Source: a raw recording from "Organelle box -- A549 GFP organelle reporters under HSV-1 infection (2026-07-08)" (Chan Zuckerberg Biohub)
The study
Live A549 human lung adenocarcinoma cells, each well carrying one GFP-tagged organelle marker, are filmed uninfected or infected with mCherry-tagged herpes simplex virus 1 (HSV-1) at MOI 3. For this marker there are 18 uninfected fields (wells A1, D1) and 32 infected fields (wells B1, C1); fields of one well may overlap and are not independent replicates.

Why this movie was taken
It is one uninfected control field, for comparison with infected wells; it was not chosen for what it shows. Four panels show the same field: top left, GFP-SEC61B (endoplasmic reticulum marker), maximum projection that may not span the full cell depth; top right, label-free phase reconstructed from brightfield, one plane; bottom left, the virus's mCherry channel, one plane (no virus was added here); bottom right, Hoechst (DNA), one plane. Spinning-disk confocal, 0.351 µm per pixel. Seven frames, at 0, 3, 6, 9, 12, 15 and 18 h after virus was added to the infected wells. Cells can move, divide or detach unseen between frames. Fluorescence is reduced in size, with fixed contrast and gamma 0.7; bright parts can saturate. Bleaching, drift and focus are uncorrected.

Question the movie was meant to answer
Without virus, do the ER reporter, nuclei, cell shape and cell number change over 18 h, and if so how?

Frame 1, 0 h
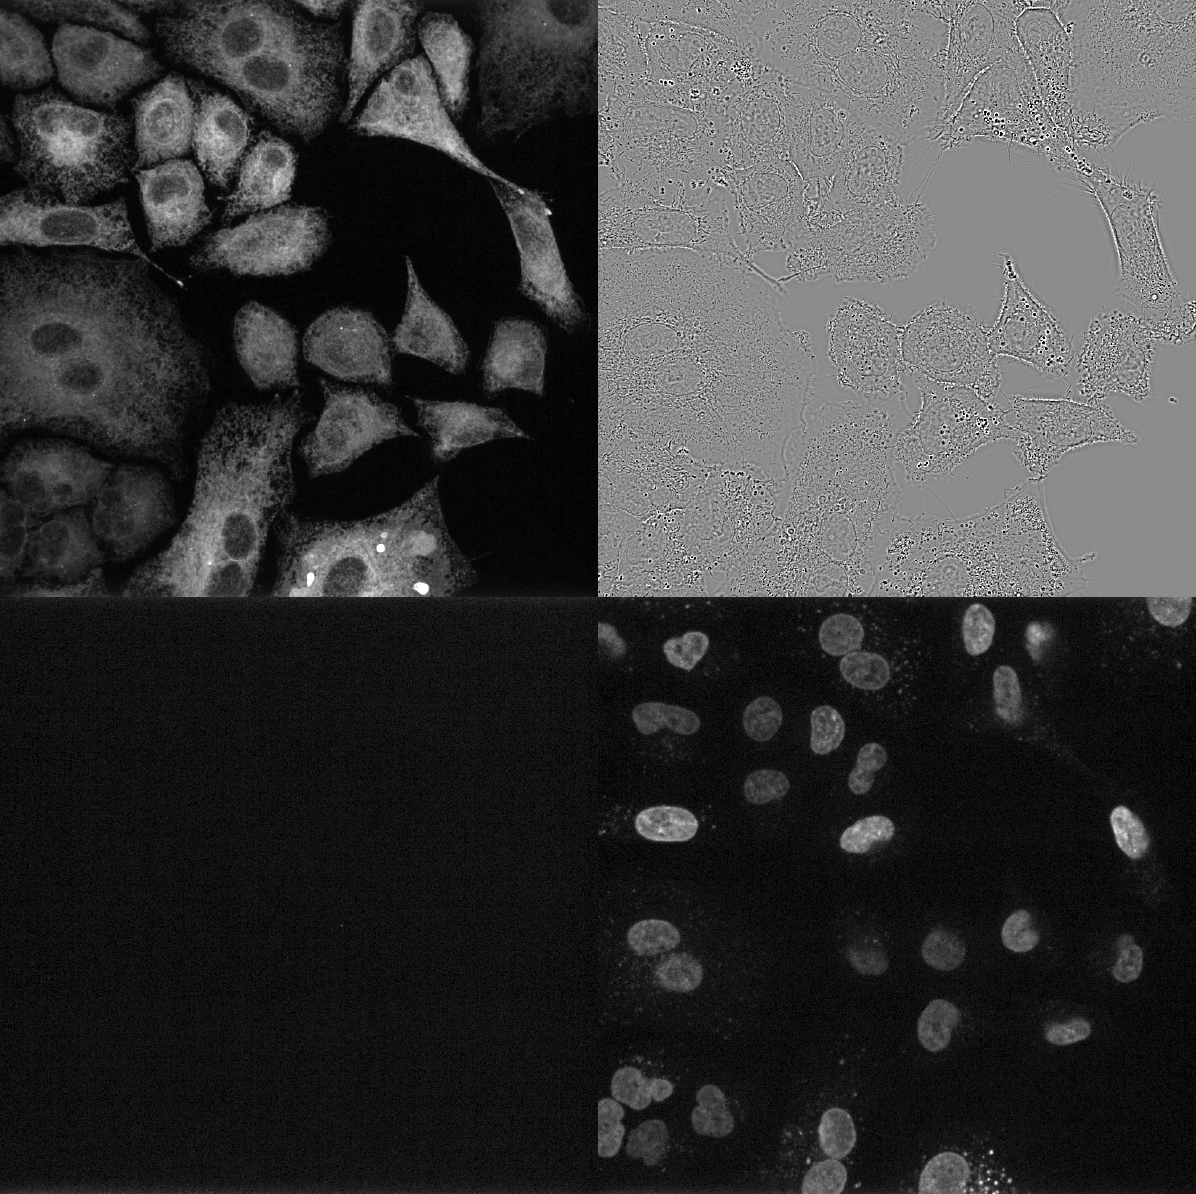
A549 cells are lung adenocarcinoma cells that spread, crawl and divide on the substrate, and this field shows how they behave without virus. SEC61B is a subunit of the ER translocon, through which new secretory and membrane proteins enter the ER, so GFP-SEC61B outlines the nuclear envelope, the dense ER around it and the peripheral network. HSV-1 makes its envelope glycoproteins in this ER and buds through the nuclear envelope, so the infected wells need a baseline for how ER and nuclei drift on their own.

At the start the cells look healthy and unevenly packed. They crowd together at the upper left and leave open substrate toward the right, where tapered, polarised cells have room to migrate. The ER is continuous, with nuclei excluded as dark ovals and a lacy mesh at the thin edges of spread cells. Reporter level varies between cells; the very large, flat binucleate cell is dim, probably partly because its ER is spread thin. One cell at the lower edge holds saturated GFP bodies, perhaps overexpressed reporter packed into ER whorls or aggregates. About thirty nuclei are in interphase, several lobed or paired, probably reflecting earlier failed divisions in this aneuploid line. I see no condensed mitotic chromosomes, and the mCherry channel is empty, as expected.

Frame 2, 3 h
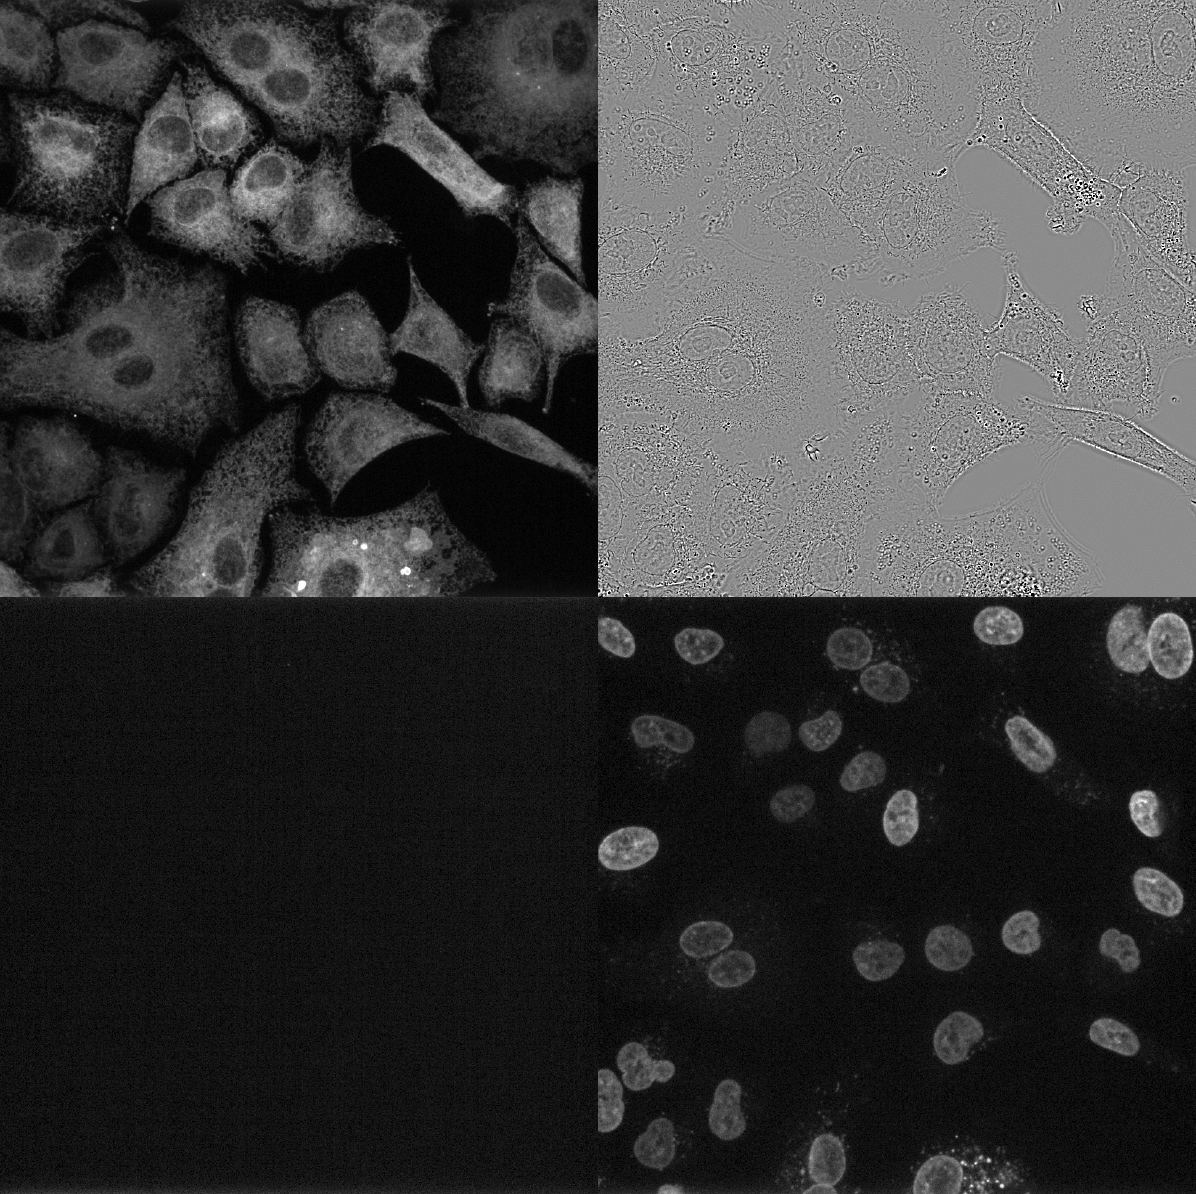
Over these three hours the cells mainly spread and crawl. The cell below the upper cluster pushes a broad, ragged front into open substrate, and a spindle-shaped cell stretches toward the free space at the lower right. The giant binucleate cell turns from disc-like to angular, and its two nuclei shift together by about a nuclear width, as expected if they are carried by one cytoskeleton. Flattening, probably driven by actin protrusion and new adhesions, thins the cytoplasm, and SEC61B shows the ER mesh more clearly at several cell edges. The ER extends with the cell, probably along microtubules. In the lower-edge cell the bright GFP bodies remain, but their saturated area falls by about half while the ER around them dims only by about a tenth, so the bodies are already shrinking or dispersing.

Some indented nuclei become smoother, including the pinched one in the upper cluster, so part of the lobing I attributed to failed division was probably reversible deformation or tilt. Nuclear number stays near thirty; I see no mitotic figures, and gains and losses at the field edges could hide small changes. mCherry remains absent.

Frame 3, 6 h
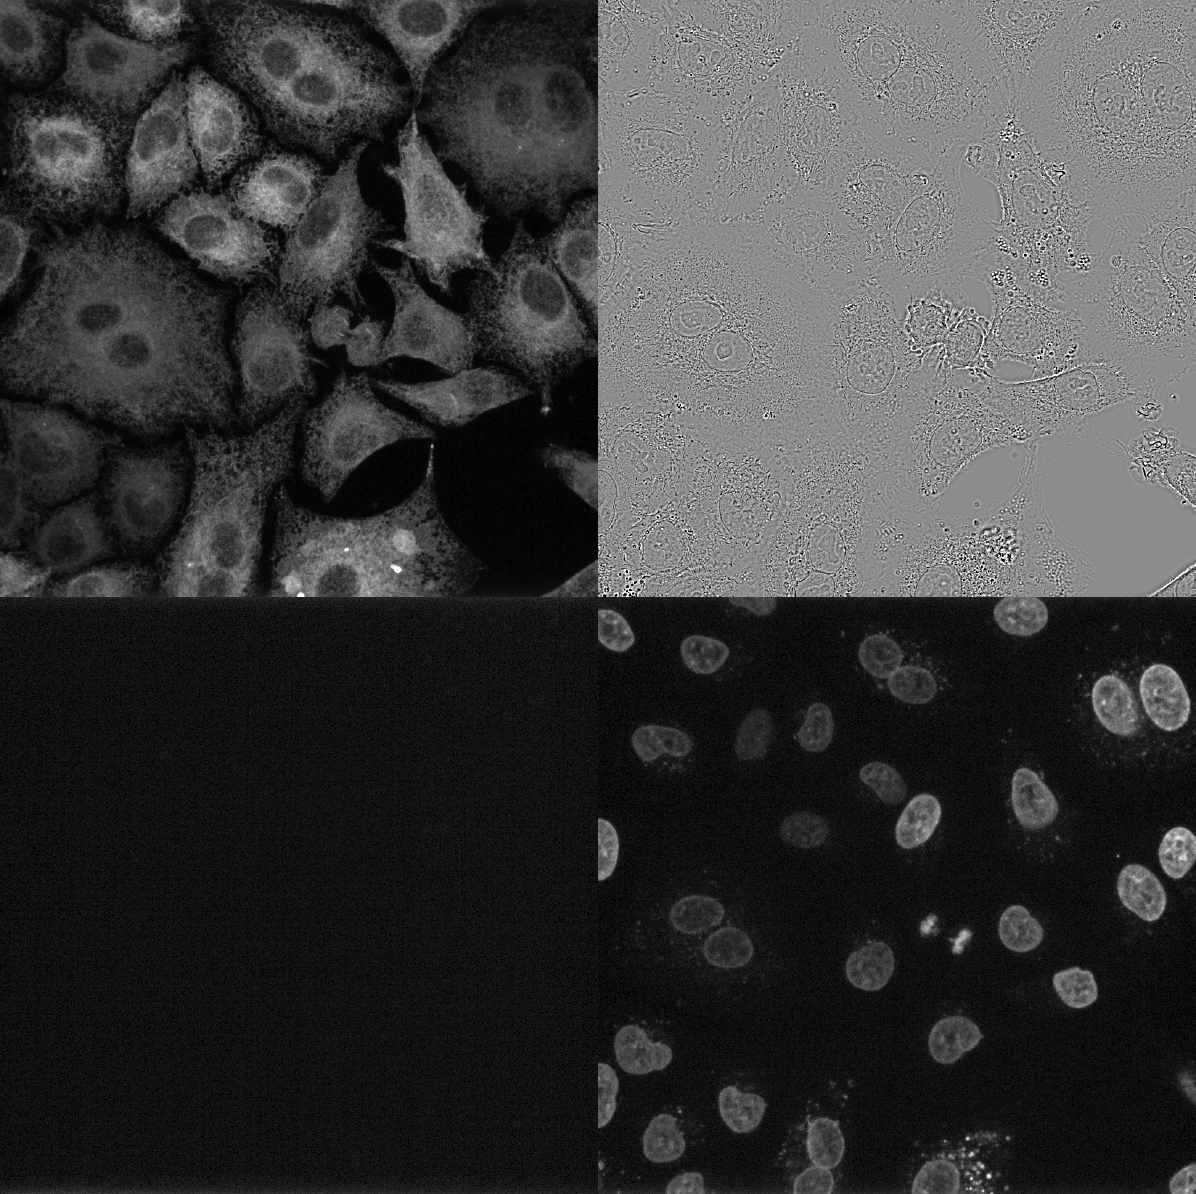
One cell has entered mitosis and almost finished it. At the centre of the field, two small rounded daughters remain joined by a narrow cleavage furrow, each with a compact, bright Hoechst mass, which places them in late anaphase or telophase. The mother was probably the right-hand cell of the central pair, whose nucleus was in interphase at 3 h, so envelope breakdown and chromosome separation fit within three hours. GFP-SEC61B fills both daughters, so the ER is being partitioned between them; short bright strands near the furrow may be midzone ER or membrane gathering on chromatin, but this resolution cannot tell.

Around them, the elongated cell at the upper right draws in its rear to a thin tether and fans out a spiky front, carrying its nucleus along. In the left-hand giant cell the two nuclei stay about 16 µm apart, much as at the start, while in the giant at the upper right the two touching nuclei separate from about 14 to 18 µm, so paired nuclei can slide within one cytoplasm. Cells at the lower right moved too far to match confidently. The bright bodies in the lower-edge cell shrink further; ER brightness elsewhere changes little, and mCherry stays absent.

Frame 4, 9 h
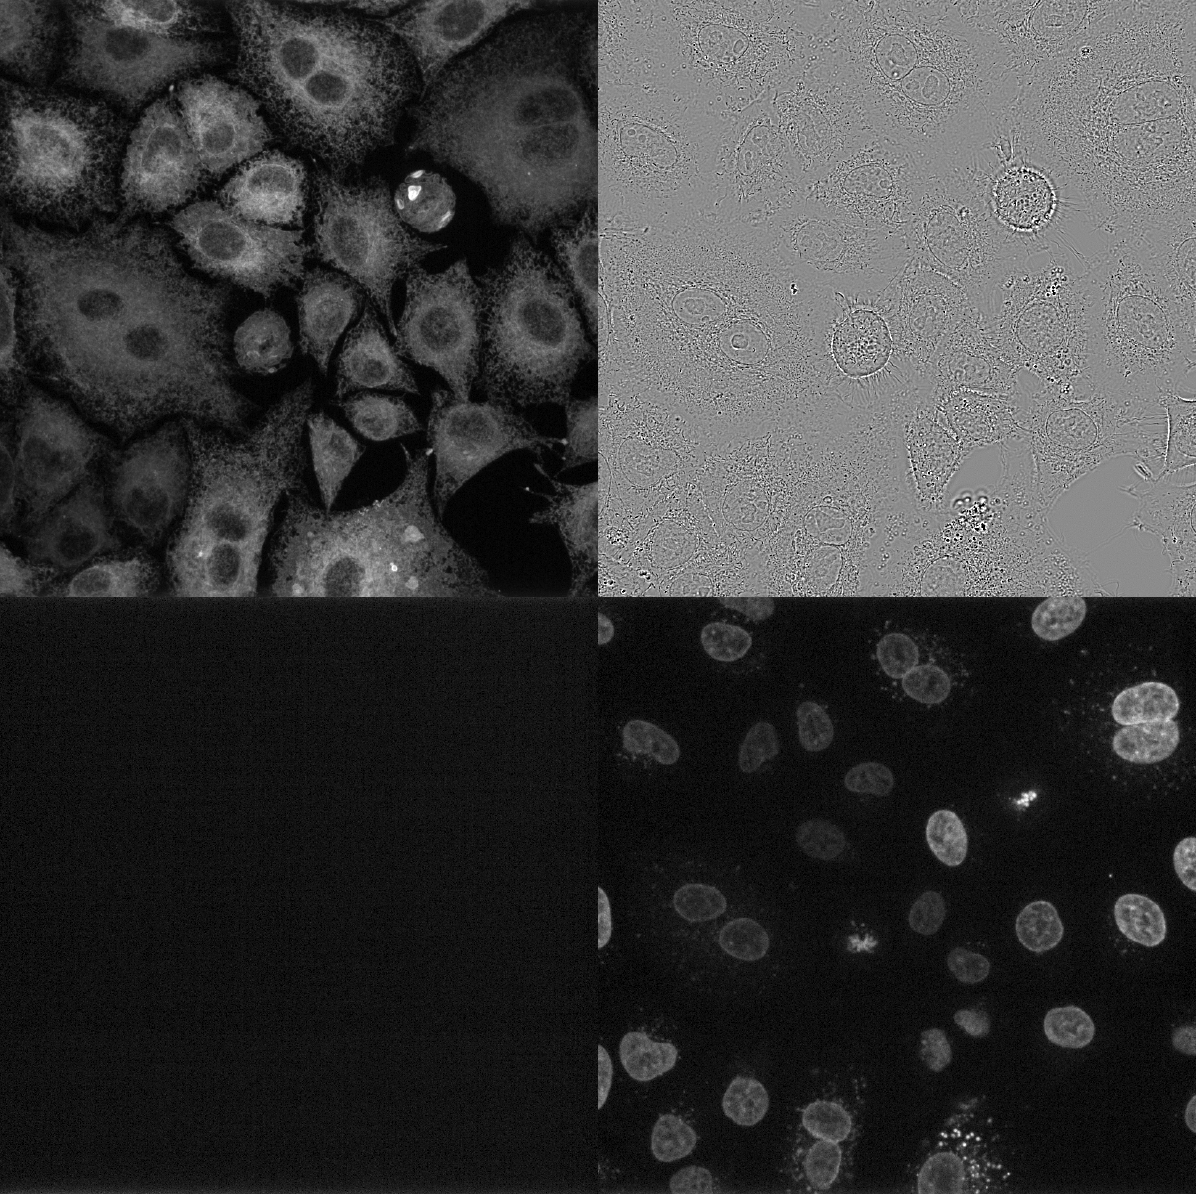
Division now dominates this field. The two telophase daughters have probably become the two small, newly spread cells at the centre. Each has a small nucleus in a continuous SEC61B network, so envelope and ER reassembled within three hours. Just below, one interphase cell appears to have been replaced by two small cells with compact nuclei, implying a whole mitosis between frames.

Two more cells have rounded up in mitosis: the fan-shaped migrator at the upper right and the cell beside the left-hand giant cell. Both have condensed chromosomes without a nuclear outline, and retraction fibres mark their former footprint; the irregular chromatin suggests prometaphase or metaphase. Their ER has lost its mesh. The upper-right cell now has saturated GFP patches, mostly near the cortex, absent at 6 h, perhaps ER sheets stacked as the cell rounded. Apoptosis is less likely without visible blebbing.

Dividing cells thus create small nuclei and bright ER patches without virus; mCherry stays absent.

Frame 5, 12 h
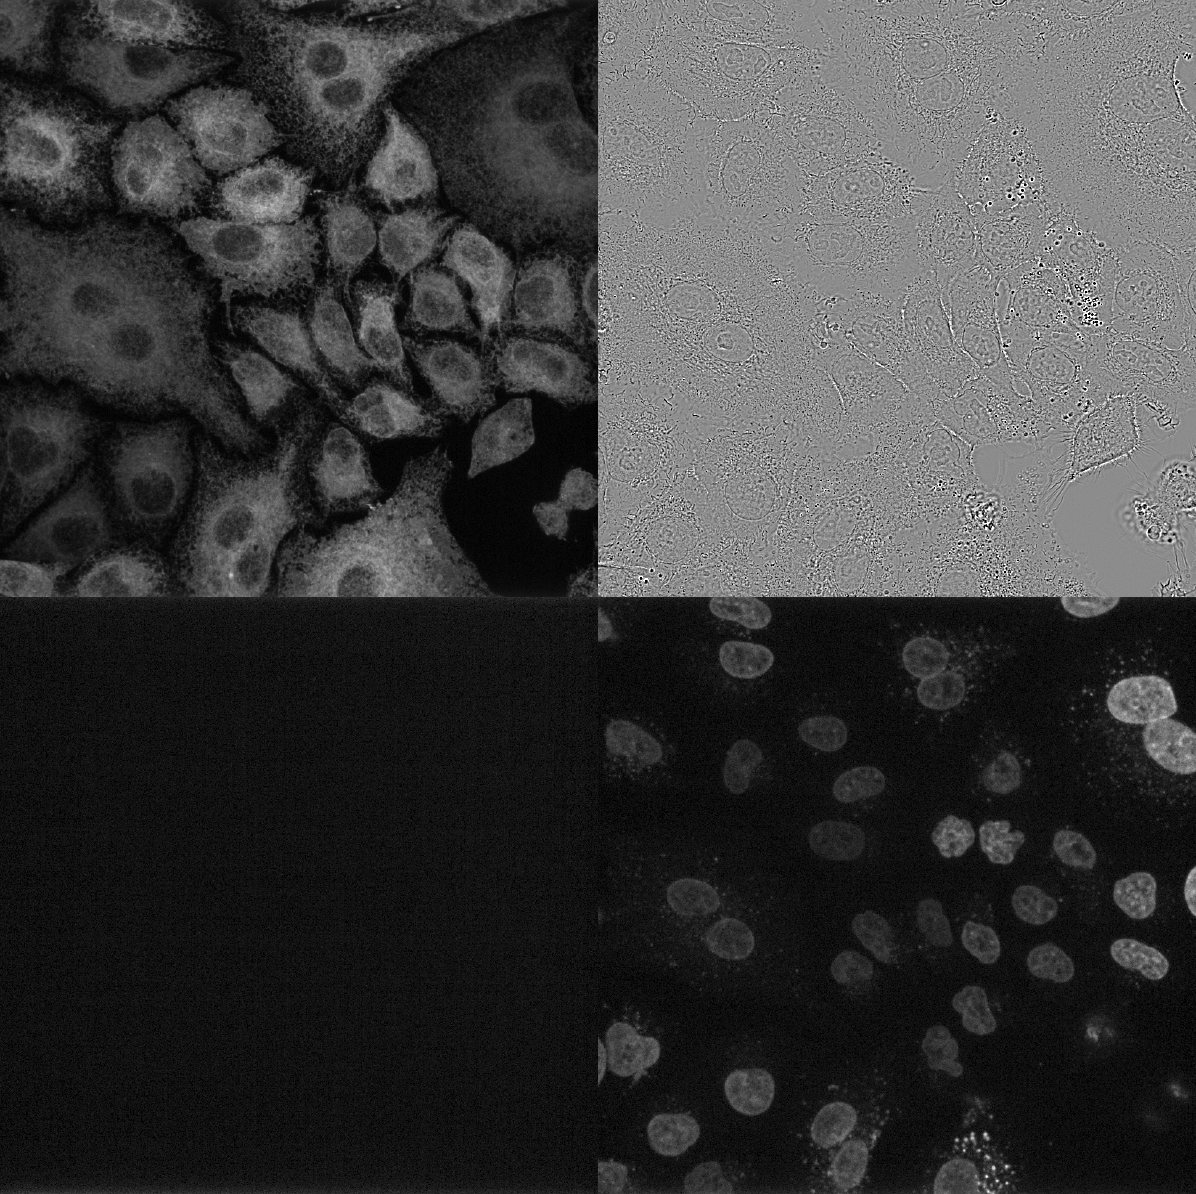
Mitotic cells are finishing division and a new wave has passed through, so one patch becomes a crowd of small daughters. Both cells rounded at 9 h have exited: the left one is probably replaced by two small cells beside the giant cell, the upper-right one by two bright, tapered cells, though that pairing is less certain. Three interphase nuclei to the right of centre also appear replaced by pairs. The two lumpy, mirrored nuclei are probably the newest, since envelopes re-form around clustered chromosomes before smoothing. Nuclei rise from the high thirties to just over forty, despite edge traffic.

GFP-SEC61B is again a continuous reticulum excluded from each daughter nucleus. The saturated patches are gone, which favours reversible mitotic ER stacking over lasting aggregates; the lower cell's bodies have also faded, so those are not permanent either.

At the lower right, a two-lobed pair looks like late cytokinesis; an angular neighbour lacks a clear nucleus and may be in mitosis, but its chromatin is out of focus. mCherry stays absent.

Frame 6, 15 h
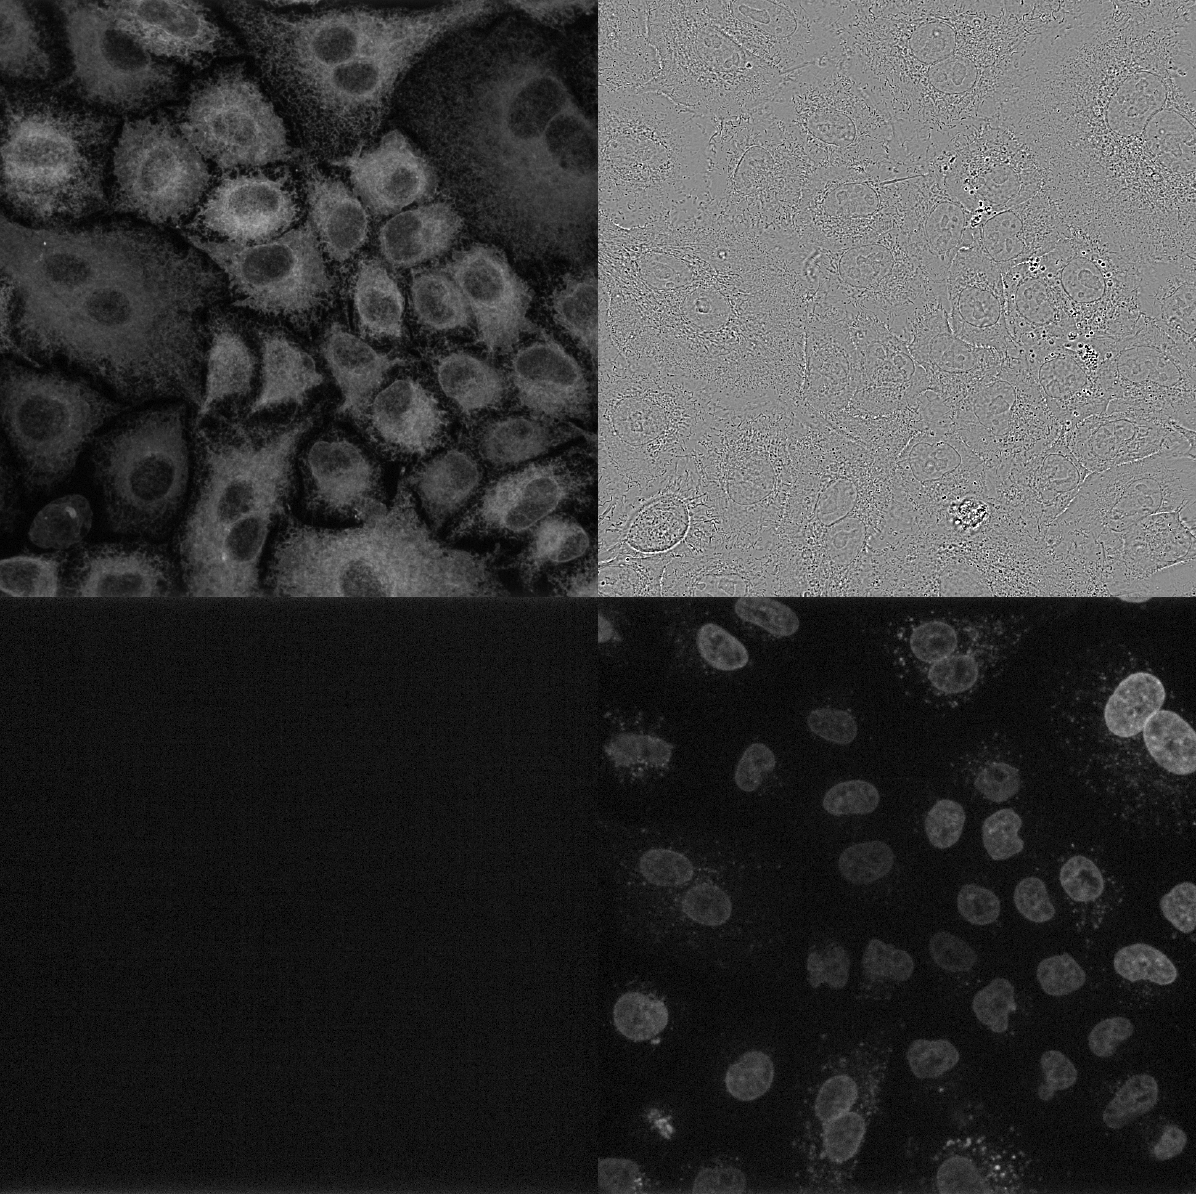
The cells leaving mitosis are settling into interphase and closing the last open substrate. At the lower right, the two-lobed pair and its angular neighbour are replaced by a group of spread cells with four interphase nuclei. This fits completed cytokinesis plus a division of the angular cell, though immigration across the edge is possible. SEC61B again forms a mesh around dark nuclei in them.

The two lumpy, mirrored nuclei are now smoother, one still notched, supporting recent mitotic exit. Yet the small pair beside the left-hand giant cell now has creased nuclei, so lumpiness alone does not date a division; neighbours or narrow cell shape may deform them. The giant cell has withdrawn its long tail next to them.

At the lower left, a spread cell has rounded into mitosis, with condensed chromatin and retraction fibres. Its reporter level is low, so its one compact ER strand looks dim, yet that strand is nearly seven times brighter than the rest of the cell's ER, at least as strong a local concentration as in the cell with saturated patches at 9 h. Mitotic ER is known to convert from tubules toward sheets [PMC5021524], so both may be stacked or folded sheets seen at different expression levels. Nuclear number holds near forty, and mCherry stays absent.

